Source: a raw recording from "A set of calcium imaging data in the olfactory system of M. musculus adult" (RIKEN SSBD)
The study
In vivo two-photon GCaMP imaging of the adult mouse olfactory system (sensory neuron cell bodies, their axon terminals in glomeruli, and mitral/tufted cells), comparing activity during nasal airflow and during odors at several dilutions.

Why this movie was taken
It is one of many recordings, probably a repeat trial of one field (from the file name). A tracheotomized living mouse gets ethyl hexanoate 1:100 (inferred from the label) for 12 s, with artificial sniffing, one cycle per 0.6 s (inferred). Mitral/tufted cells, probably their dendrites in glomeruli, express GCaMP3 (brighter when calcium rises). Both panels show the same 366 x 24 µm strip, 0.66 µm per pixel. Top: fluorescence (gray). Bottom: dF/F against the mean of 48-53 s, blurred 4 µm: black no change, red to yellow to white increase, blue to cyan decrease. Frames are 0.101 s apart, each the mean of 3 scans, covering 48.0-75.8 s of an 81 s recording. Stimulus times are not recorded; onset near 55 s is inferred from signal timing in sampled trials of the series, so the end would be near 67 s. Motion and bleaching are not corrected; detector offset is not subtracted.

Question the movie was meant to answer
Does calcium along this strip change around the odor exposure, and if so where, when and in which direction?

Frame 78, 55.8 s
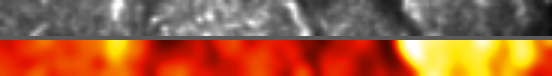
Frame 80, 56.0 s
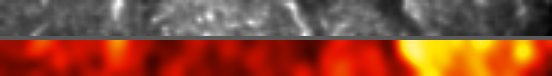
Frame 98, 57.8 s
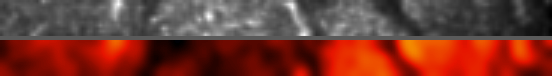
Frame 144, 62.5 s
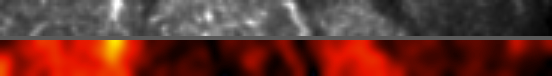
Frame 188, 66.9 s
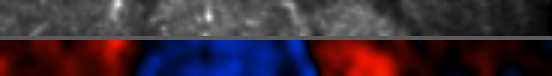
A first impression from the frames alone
The odor response moves across one neuropil domain, from the dendrite-facing side to the far edge. Seen: at 56.7 s the increase fills the domain and its local maximum is on the dendrite-facing side. By 61.4-62.3 s the maximum is on the far side. At 63.9-66.9 s it is a far-side patch, and at 67.0-68.6 s an oblique band along the far edge, while the dendrite-facing side fades first. The active border also seems to reach several micrometres further into the dark gap than at 56.7-58.3 s. The notes treat this area as one unit with one time course. Inference: it may hold two glomeruli or subcompartments, one early and adapting, the other late and outlasting the odor, or recruitment may spread among tufts. The delayed build-up and the off response might then belong to different cells. About 1 µm of lateral drift, a focus change or a change in vessel calibre at the gap could contribute at the edge, but less readily explains the shift inside the domain.

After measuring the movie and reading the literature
Two halves of one glomerulus-like patch fade differently
In four of four repeat recordings of one patch of mouse olfactory bulb about 48 µm wide, both halves brighten when the smell arrives but the half nearer a bright dendrite fades sooner, so the activity seems to shift sideways although no traveling signal was found.

The test that would name the cause is missing: there is no full-field anatomy, depth series or second odor, and all four recordings are repeats of one field. What follows holds for one patch.

The first reader saw the odor response move across a neuropil patch between a dendrite-like process and a dark oblique gap. In 4 of 4 trials the two sides do differ, but I found no travel. I removed about 1 µm of slow lateral drift and followed strips parallel to the gap. All brighten at odor onset. The near half then fades to 0.52-0.62 of its early level by 63-66.6 s; the far half keeps 0.71-0.93. The change is step-like, 5-15 µm wide, inside a 48 µm patch. Five comparison windows elsewhere differ by at most 0.09 between halves, against 0.19-0.33 here, and the difference survives without registration and with other display gammas.

The far half also brightens more at odor offset, 0.06-0.33 of its early response against -0.05 to 0.15. This is weaker evidence, because one left-region window shows rebound differences of similar size.

The moving impression comes mostly from unequal decay. The centroid shifts 2.5-3.4 µm, and the peak stays on the far side after about 56.5 s. In 2 of 4 trials it starts nearer the dendrite, and in the main trial the near edge reaches 75% of its early level about 0.45 s sooner, so an early near-side bias is real but brief. The several-micrometre extension into the gap is not there.

The simplest description is two fixed signals in one apparent domain, sharing about 99% of their energy. Light from the decaying central region mixes into the near half. At its measured strength it leaves a difference in 4 of 4 trials; at twice that strength the plateau difference disappears in the main trial, and a two-source correction is unstable. Mixing is therefore a live rival. Two abutting or depth-overlapping glomeruli would also give this step; so would tufts of sister cells with different responses.

The record carries no text on this, and the source paper was not found. The nearest paper I opened describes sharply bounded odor-tuning zones of sensory axons, in about 5% of glomeruli with OMP present; sister output cells are known to differ in time course. What may be new is zones of output-cell neuropil that differ in adaptation, but fewer than ten searches of open papers are a weak test. The decisive check is to map glomerular borders in depth and ask whether another odor splits the patch at the same line.

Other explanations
1. Lateral drift. Against: the difference is nearly unchanged with or without registration. <5% as main cause.

2. Focus drift, bleaching. A slow depth change could alter the plateau ratio and was not measured directly. Against: 4 of 4 trials, step-like, absent in control windows; the rebound follows odor offset. About 5%.

3. Vessel calibre at the gap. Against: the step is about 20 µm inside the domain; border moves <=1.5 px. <3%.

4. Light from the decaying central region in the near half. For: near bins couple to it in spontaneous fluctuations (0.1-0.24; most far bins 0.1 or less, but up to 0.16 in t4), and this coupling itself drops near the step; adding it to a far-only model raises R2 from 0.92-0.95 to 0.97-0.98. At 0.3, t3 plateaus nearly match (0.86 vs 0.88); at twice the measured coupling the t4 plateau difference vanishes (0.74 vs 0.71). Against: matching the plateau needs 0.33-0.54, matching the off level 0.40-0.55. At the measured coupling (0.07-0.22) near/far remain 0.63/0.85, 0.64/0.95, 0.67/0.85, 0.62/0.75. Subtracting the whole dendrite-side gap from the near half and the diagonal gap from the far half leaves 0.69/0.90, 0.76/1.08, 0.75/1.04, 0.58/0.81. Adding the left region makes the correction unstable: t4 plateaus match (0.63/0.65) and the t3 rebound order reverses. So a mixture is not excluded; about 30%.

5. Traveling wave or recruitment. For: earlier near-side rise in t4. Against: fixed peak after 56.5 s, step profile. About 5%.

6. Display, gamma or averaging. See tried_and_rejected. <3%.

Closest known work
Nearest opened: PMC6265328 (in part). Contiguous functional microdomains within single mouse glomeruli by two-photon and PCA; about 5% of glomeruli in OMP+/- mice or with OMP-GCaMP3, 25% in OMP-null; attributed to co-innervation by axons of different receptors. Same: sharply bounded zones inside one anatomical patch. Differs: sensory axons, and zones defined by odor tuning. Left as new: zones in (inferred) M/T neuropil that differ in adaptation to one odor, in 1 patch.

PMC6597857 (in part): different inhalation-linked calcium time courses in sister tufted cells of one glomerulus. Somata, not spatial zones of neuropil.

PMC5890244 (in part): sister M/T cells of the M72 glomerulus have temporally diverse responses. No spatial map of the glomerulus.

PMC3578271 (in part): off responses in juxtaglomerular neurons; different cells.

PMC6397951 (in part): onset latency similar within, different between, glomeruli. Fits either reading here.

PMC6175855 (searched words had no match; abstract seen): glomerular neuropil signal follows sensory input, fewer output cells respond.

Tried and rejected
Drift: measured and corrected; effect the same without correction. Duplicate frames none, saturation 0.03% of pixels. Display gamma: exponents 0.8-1.6 change near and far ratios by 0.05 or less. Upper and lower halves of the strip agree. Averaging 3 scans (0.1 s) and smoothing over a few µm cannot make a difference lasting seconds between zones 20 µm apart, though smoothing can widen the step (inference). The 24 µm strip can hide glomerular borders above and below it, and two-photon depth blur can superpose units; this excerpting could make two units look like one patch. Widening into the gap and a traveling peak: not found. Onset gradient: inconsistent across trials. Sniff phase: weak, frequency-variable modulation; not relied on. Contamination: single-source correction at measured strength leaves a difference; stronger or two-source corrections do not always. An argument error stopped a check after its file checks; the rest was redone as a check. No full-field anatomy, z-stack or other odor was available.

